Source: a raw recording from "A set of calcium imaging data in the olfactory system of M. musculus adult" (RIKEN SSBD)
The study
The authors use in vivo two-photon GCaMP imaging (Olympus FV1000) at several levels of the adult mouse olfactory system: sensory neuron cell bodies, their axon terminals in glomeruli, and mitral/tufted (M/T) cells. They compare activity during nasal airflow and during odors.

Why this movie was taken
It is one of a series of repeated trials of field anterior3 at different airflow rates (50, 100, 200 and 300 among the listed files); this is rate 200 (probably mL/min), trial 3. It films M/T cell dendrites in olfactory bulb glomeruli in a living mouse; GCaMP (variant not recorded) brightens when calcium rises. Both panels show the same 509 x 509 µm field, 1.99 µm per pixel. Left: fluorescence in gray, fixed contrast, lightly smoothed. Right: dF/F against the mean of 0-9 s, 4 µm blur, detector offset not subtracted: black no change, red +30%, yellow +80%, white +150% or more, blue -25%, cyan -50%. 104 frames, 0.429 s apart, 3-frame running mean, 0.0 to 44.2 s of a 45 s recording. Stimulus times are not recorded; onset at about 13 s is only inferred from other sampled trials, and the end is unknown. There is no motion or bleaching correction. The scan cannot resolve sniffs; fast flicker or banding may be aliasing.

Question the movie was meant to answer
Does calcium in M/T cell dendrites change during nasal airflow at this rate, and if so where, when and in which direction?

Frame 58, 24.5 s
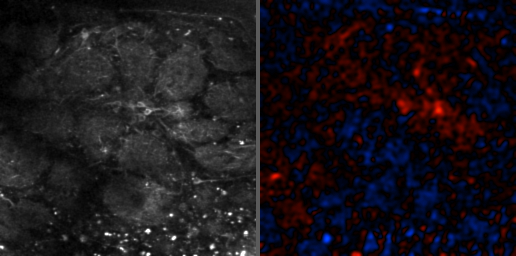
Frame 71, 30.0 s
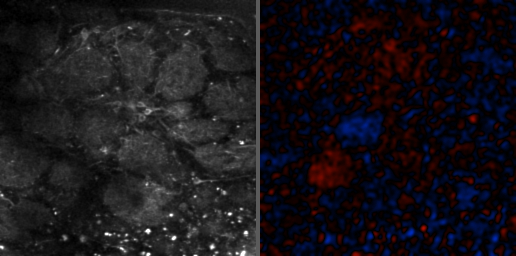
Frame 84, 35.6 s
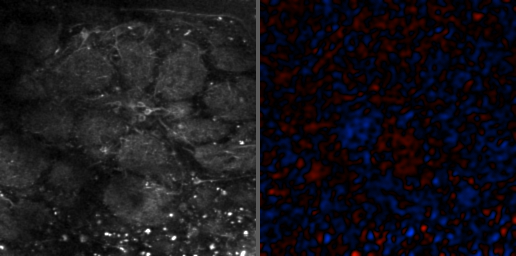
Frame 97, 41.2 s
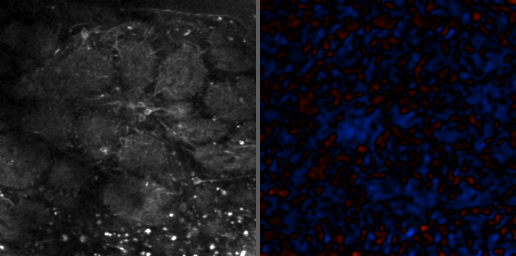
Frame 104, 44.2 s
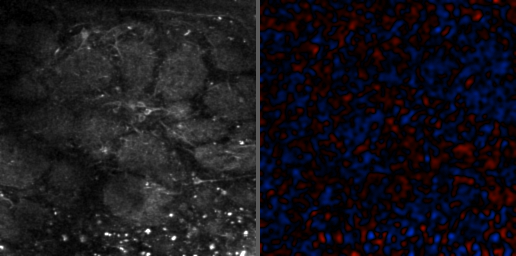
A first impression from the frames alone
Calcium in one former responder falls below rest as its response ends and stays low for nearly 19 s. Seen: the decrease follows the borders of the tuft, appears by 24.5-24.9 s at about 7%, fluctuates at 4-7%, and is still about 4% at 44.2 s. The notes report the same dip in repeat trials and earlier at rate 50, when the response ended earlier. Known: after-hyperpolarization alone rarely lasts this long. Inference: these tufts lose a tonic resting drive through lasting periglomerular inhibition, presynaptic depression or sensory adaptation. The larger, longer response of the strongest pair is not followed by an equally deep dip, so response size alone does not explain it. Vessel dilation or absorption above this glomerulus is an untested alternative.

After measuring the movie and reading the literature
An airflow-driven glomerulus goes quieter than rest afterwards
After air blown through the nose excites most units of a mouse's smell centre, one of them falls slightly below its resting calcium level in all six trials examined and in most of them stays low to the end of the recording; why it does so is untested.

Nasal airflow excites nearly every glomerulus in this field. Most then settle within a few percent of rest. Glomerulus A, left of the strong pair, falls to -10.8% within two seconds and is still 6-7% low at the end, with pooled controls near -1%. The footprint is A's own outline and survives motion correction; puncta sharpness argues against defocus.

A's late mean is negative in 6 of 6 trials and clearly so in 5; at rate 50 it is weak, interrupted and depends on the part of the baseline used. A is deepest on average among 16 ROIs but not in every trial. A second glomerulus, upper right, is mildly low in 6 of 6. The single rate-300 trial is deepest (-14.6%), but bright puncta also dim by about 6% there, so flow dependence is not established.

The first reader's "as its response ends" holds if it means A's own response. At rates 50 and 100 A is below rest by 18.9 and 20.6 s; in the rate-100 trial the strong pair is active until about 24 s.

Is it lost resting activity? The support is real but limited. A and the upper-right glomerulus show the two largest falls in shot-noise-free resting fluctuation of 16 ROIs (to 0.38 and 0.31). Yet A's fall is 5 of 6 trials (p=0.062), and the relation across ROIs disappears without the two dippers and three late risers. An inside-A comparison that looked decisive against a vessel shadow mostly sampled the edge; deeper inside, the dip is graded with responsiveness (-5% to -11%), which argues more weakly. Bigger responders dip more overall, so response size contributes, but three larger responders dip only 1-3%. Inhibition from late-rising neighbours has the wrong timing.

What is seen: a repeatable, glomerulus-bounded low state. What is untested: its cause. Sensory adaptation fits peripheral habituation lasting minutes and reduced glutamate during suppression, but spontaneous firing in rat bulb survived sensory block. No insensitive channel, breathing trace or axon imaging exists here.

The nearest opened work shows clean-air suppression within an inhalation and a glomerulus-specific basal activity map supported by airflow. What remains is a low state of up to about 20 s after airflow excitation, in one or two glomeruli of one field. The likely source paper (Iwata et al. 2017) could not be opened, so its Fig. 1E is unchecked.

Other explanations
1) Lasting local inhibition (periglomerular, GABA-B/D2 presynaptic). For: glomerulus-specific. Against: 20 s is long (established knowledge). Not excluded; about 25%.
2) After-hyperpolarization or calcium undershoot in the tufts. For: larger responders dip more across 16 ROIs (rho=-0.65, p=0.007), and K, B, B2 and J all have negative means. Against: K (+373%), B (+320%) and J (+259%) dip only -2.8, -1.9, -1.1%. About 15%.
3) Vessel dilation/absorption over A. For: no insensitive channel, and the inside-A control was mostly edge pixels. Against: sharp glomerular border, gradient with responsiveness, and a 6-14% absorption would not lower fluctuation variance by about 60% (calculation), although that fall is only p=0.062. About 10%.
4) Lateral inhibition from late risers C/D. Against: at rates 50/100 A dips before they rise; at rate 50 A rises with them. About 6%.
5) Bleaching or focus. For: puncta dim 2-6%. Against: sharpness unchanged, several larger/brighter responders fall less, A resumes its level in the next recordings as far as F0 shows (32.5-33.3 at rate 200, trial order presumed from file names). About 4%.
6) Aliased breathing at 0.43 s per frame. Could change the fluctuation result; a same-sign mean dip in 6/6 is harder to produce. About 5% for the mean, about 30% for the fluctuation.

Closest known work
Nearest, opened: PMC6597857: clean-air inhalation alone can suppress mitral, tufted and some OSN-input signals. Same: airflow lowers calcium below baseline. Differs: within single inhalations at 0.25 Hz, not tens of seconds after strong excitation.
PMC13116878 (opened): glomerulus-specific basal activity in awake mice, sustained partly by endogenous and airflow-evoked OSN firing. Differs: no dip after an airflow response in the passages read; basal activity is suppressed by anesthesia (state here not recorded).
PMC8059884 (opened): suppressive M/T calcium usually comes with glutamate below baseline. Differs: odors.
PMC4585128 (opened): 30 s odor habituates glomerular responses for minutes, peripherally. Differs: evoked responses, not resting level.
PMC3166066 (opened): OSN block does not change spontaneous bulb firing in rat; counts against a peripheral source.
PMC3610170 (opened), PMC7335155, PMC12506969: nothing equivalent in the passages read. PMC3027679, PMC3398873: not opened.
Left as new: a glomerulus-selective low state lasting up to about 20 s after excitation by airflow, in one field.

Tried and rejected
Motion correction to remove the dip (did not). Defocus (puncta sharpness unchanged). Response size as sole cause (contributes, rho=-0.65, insufficient). Late-rising neighbours as inhibitors (timing). Size of resting fluctuation as predictor of dip (rho=0.24, p=0.37).
MY OWN CLAIMS WITHDRAWN: the weakest-pixel control inside A (mostly edge); the dip-fluctuation correlation as a general relation (rho 0.04 without the two dippers and three risers; without the first 4 frames the last value is 0.33, p=0.33). A dose-response with flow is not established: one trial each at 50, 100, 300, and -3 to -8% within rate 200.
PROCESSING: the 3-frame running mean smooths time and can shift edges by about 0.4 s but cannot make a 20 s dip; block tests used non-overlapping averages, and fluctuation used 3-frame differences. Each movie is dF/F-normalized to 0-9 s only in the right panel; I used the gray panel. A rising or falling baseline could bias the dip; thirds of the baseline change it by up to 5 points at rate 50 (-2.2, -4.9, 0.0) and by 4 at 200_1.

